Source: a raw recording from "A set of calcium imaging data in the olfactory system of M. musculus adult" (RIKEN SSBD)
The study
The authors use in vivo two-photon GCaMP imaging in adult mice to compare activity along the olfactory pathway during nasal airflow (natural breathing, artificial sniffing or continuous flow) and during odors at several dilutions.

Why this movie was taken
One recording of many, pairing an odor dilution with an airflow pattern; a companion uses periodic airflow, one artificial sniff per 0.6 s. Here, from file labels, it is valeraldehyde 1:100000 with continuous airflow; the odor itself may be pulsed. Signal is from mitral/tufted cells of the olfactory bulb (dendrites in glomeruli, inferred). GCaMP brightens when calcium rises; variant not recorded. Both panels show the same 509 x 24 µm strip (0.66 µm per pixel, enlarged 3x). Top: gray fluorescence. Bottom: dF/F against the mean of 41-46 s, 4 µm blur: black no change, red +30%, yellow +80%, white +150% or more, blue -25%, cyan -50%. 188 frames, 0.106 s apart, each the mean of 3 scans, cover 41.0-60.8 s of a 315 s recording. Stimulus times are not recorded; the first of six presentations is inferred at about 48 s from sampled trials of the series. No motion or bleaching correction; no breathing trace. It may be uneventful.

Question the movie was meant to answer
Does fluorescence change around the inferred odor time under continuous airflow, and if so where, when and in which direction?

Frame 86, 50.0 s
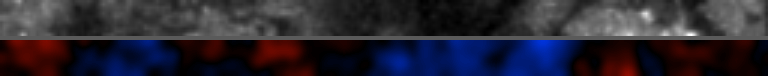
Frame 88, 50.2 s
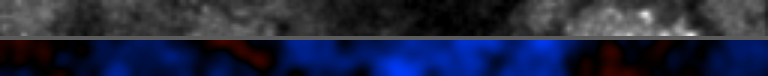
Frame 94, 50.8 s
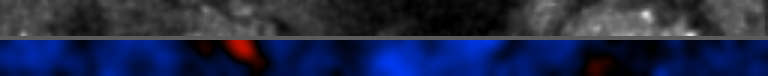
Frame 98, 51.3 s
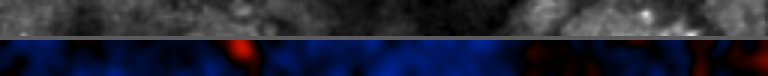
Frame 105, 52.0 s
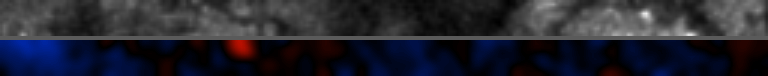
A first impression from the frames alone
One cell-sized body switches on as the bursts end and then cycles slowly for about 8 s. Seen: before the odor time this spot is within flicker. From about 50.2-50.8 s it climbs to 20-35% while nearly all its neighbours dip, falls near 52.6 s, rises again near 53.9 s, stays raised at 55.6-57.3 s, reaches its mean by about 58.6 s and brightens again at 60.8 s. Its location stays fixed. Clearing calcium cannot grow, and the returns to a raised level suggest repeated bouts a few seconds apart rather than one slow transient. Inference: a juxtaglomerular or tufted cell is released from inhibition, or pushed into slow intermittent firing, by a response lasting about 1 s. Offset-responding neurons around glomeruli are known, but slow repeated bouts after one brief response are not explained by the background. A small lasting focal change that brings a bright body into the plane remains possible.

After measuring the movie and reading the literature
One bulb cell lights up after odor response
In a living mouse's olfactory bulb, one cell-sized spot shows no rise of its own while nearby odor-driven activity peaks, then brightens as that activity ends and stays unevenly bright for about eight seconds; it did this in both recordings available (2 of 2, one presentation each), but the slow ups and downs were not the same in the two.

What cannot be tested comes first: odor-off time is unknown, odor duration was not varied, and there is no z-stack, cell label, breathing trace or odor-free trial. Cause and mechanism stay open, and everything below concerns one body and two presentations.

Dendrites in this strip answer the dilute odor with two large bursts at about 48.9 and 49.5 s. One oval body about 12 um wide, beside the dark groove left of the strongest responder, rises no more than its surround during them. As they collapse it brightens: it leaves its baseline range at 50.3 s and peaks at 51.6 s, while the adjoining patch dips about 25%. Humps follow at 53.9 and 56-57 s, then a near return to baseline at 59 s and a rise by 60.8 s. They exceed frame noise and the pre-odor range. The first reader's description holds.

Under periodic airflow the same body does not exceed its ring during the two odor bursts, rises at 50.3 s and peaks at 51.7 s at the same height. The delayed rise is thus present in 2 of 2 recordings, and in 0 of 138 distant positions scanned in both.

The bouts do not repeat. Under periodic airflow the signal mostly declines, with one rebound at 57.9 s, and the two late traces correlate at -0.41. Irregular firing on a decaying response fits both; 'cycling' is too strong.

Could processing have made it? Each frame averages three scans and the image is enlarged, which blurs edges and smooths time by 0.1 s but cannot make a local rise over seconds. The blurred color panel lowers its size and rounds its outline. The excerpt shows one of six presentations, so reliability beyond it is unknown. Sliding the baseline image gives at most 0.11, against 0.78. A focus change is less easily dismissed: in the periodic movie one distant window covaries with the late trace (r -0.63; y shift 0.52), its sharpness falls slightly, and motion terms absorb 36-41% of the late variance in the two movies. Yet nothing else brightens.

The best reading is an offset-type response (about 55%), with a fixed-delay response next (about 30%). The nearest known work is PMC3578271, which proved offset cells around mouse glomeruli and saw rebound in some inhibited cells; PMC13066794 reports offset activity of mitral/tufted dendrites lasting seconds. What is left as new is small: the 8-9 s uneven course in one cell-sized body. It would matter more in a tufted cell, since PMC4219419 found no off-responses in almost 1000 external tufted cell-odor pairs, but cell type is untested. The source paper was not found. Next: the same trace across all six presentations, and odor pulses of different length.

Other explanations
1) Delayed ON response with a fixed latency. About 30%. For: same 1.7 s delay from burst onset in both movies. Cannot be separated from offset, because burst duration is also the same in both.
2) Odor-evoked focus change bringing a bright body into plane. About 8%; no z-stack, so not excluded, and an odor-evoked movement could repeat in both recordings. For: periodic late-trace covariation with one far window (r -0.63, y 0.52) and 36-41% of late variance absorbed by motion/sharpness terms. Against: sharpness elsewhere changes little (0.0912 to 0.0894 and 0.0718 to 0.0733 continuous; 0.0889 to 0.0858 periodic, the largest, more than two baseline sd), in-plane shifts are under 0.1 um, and no other structure brightens.
3) Spontaneous activity that happened to follow odor. About 5% for the first rise, which came at the same time in 2 of 2; about 50% for the later humps, which differ between movies.
4) Out-of-focus glomerular light. About 2%: the adjoining patch is falling, then below baseline, as the body rises.
5) Humps driven by breathing. Not testable, no breathing trace; the ring shows no matching humps.

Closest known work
NEAREST: PMC3578271 (opened), mouse juxtaglomerular neurons in vivo, dye-based two-photon imaging. Same: a cell body beside glomeruli with a calcium rise at odor offset, proved to be OFF by varying duration; 3% of responding cells; 4 of 7 inhibited cells rebounded after odor. Left as new here: only the 8-9 s uneven course in one body, which I did not find in the passages read, and the repeat under two airflow patterns.
PMC13066794 (opened): mouse mitral/tufted glomerular dendrites, GCaMP6f, awake, 5 s odor; separate ensembles respond after offset and persist for seconds; release of inhibition proposed. So seconds-long offset activity is not new either.
PMC4219419 (opened): off-responses occasional in mitral cells, rare in glomerular interneurons, none in almost 1000 external tufted cell-odor pairs.
PMC6597857 (opened): prolonged mitral/tufted excitation, often longer than the 4 s between inhalations.
PMC3610170 (opened): apparent offset responses can come from sniff bursts in awake mice.
PMC6397952 (opened): mitral/tufted cells selective for concentration decrements.
PMC4254087 (abstract only): mitral bursts over 100 s, much slower.

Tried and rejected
Sliding the baseline image to mimic the rise: at most 0.08-0.11, too small.
Scan of 156 bright positions for other such bodies: none besides this one in both movies.
First registration window overlapped the body and gave a spurious r=-0.92; replaced in a check.
My first report gave |r| <= 0.38 for all body-free windows; that held for the continuous movie only, and is corrected above.
A process leaving the body: a tail at x 253-265 brightens slightly earlier (+0.38 and +0.18), but it lies on the flank of the bright patch; not used.
Suppression of the body during the bursts: -0.10 and +0.01; inconsistent, not claimed.
Regular rhythm or shared bout pattern: uneven intervals; r=-0.41 between movies.

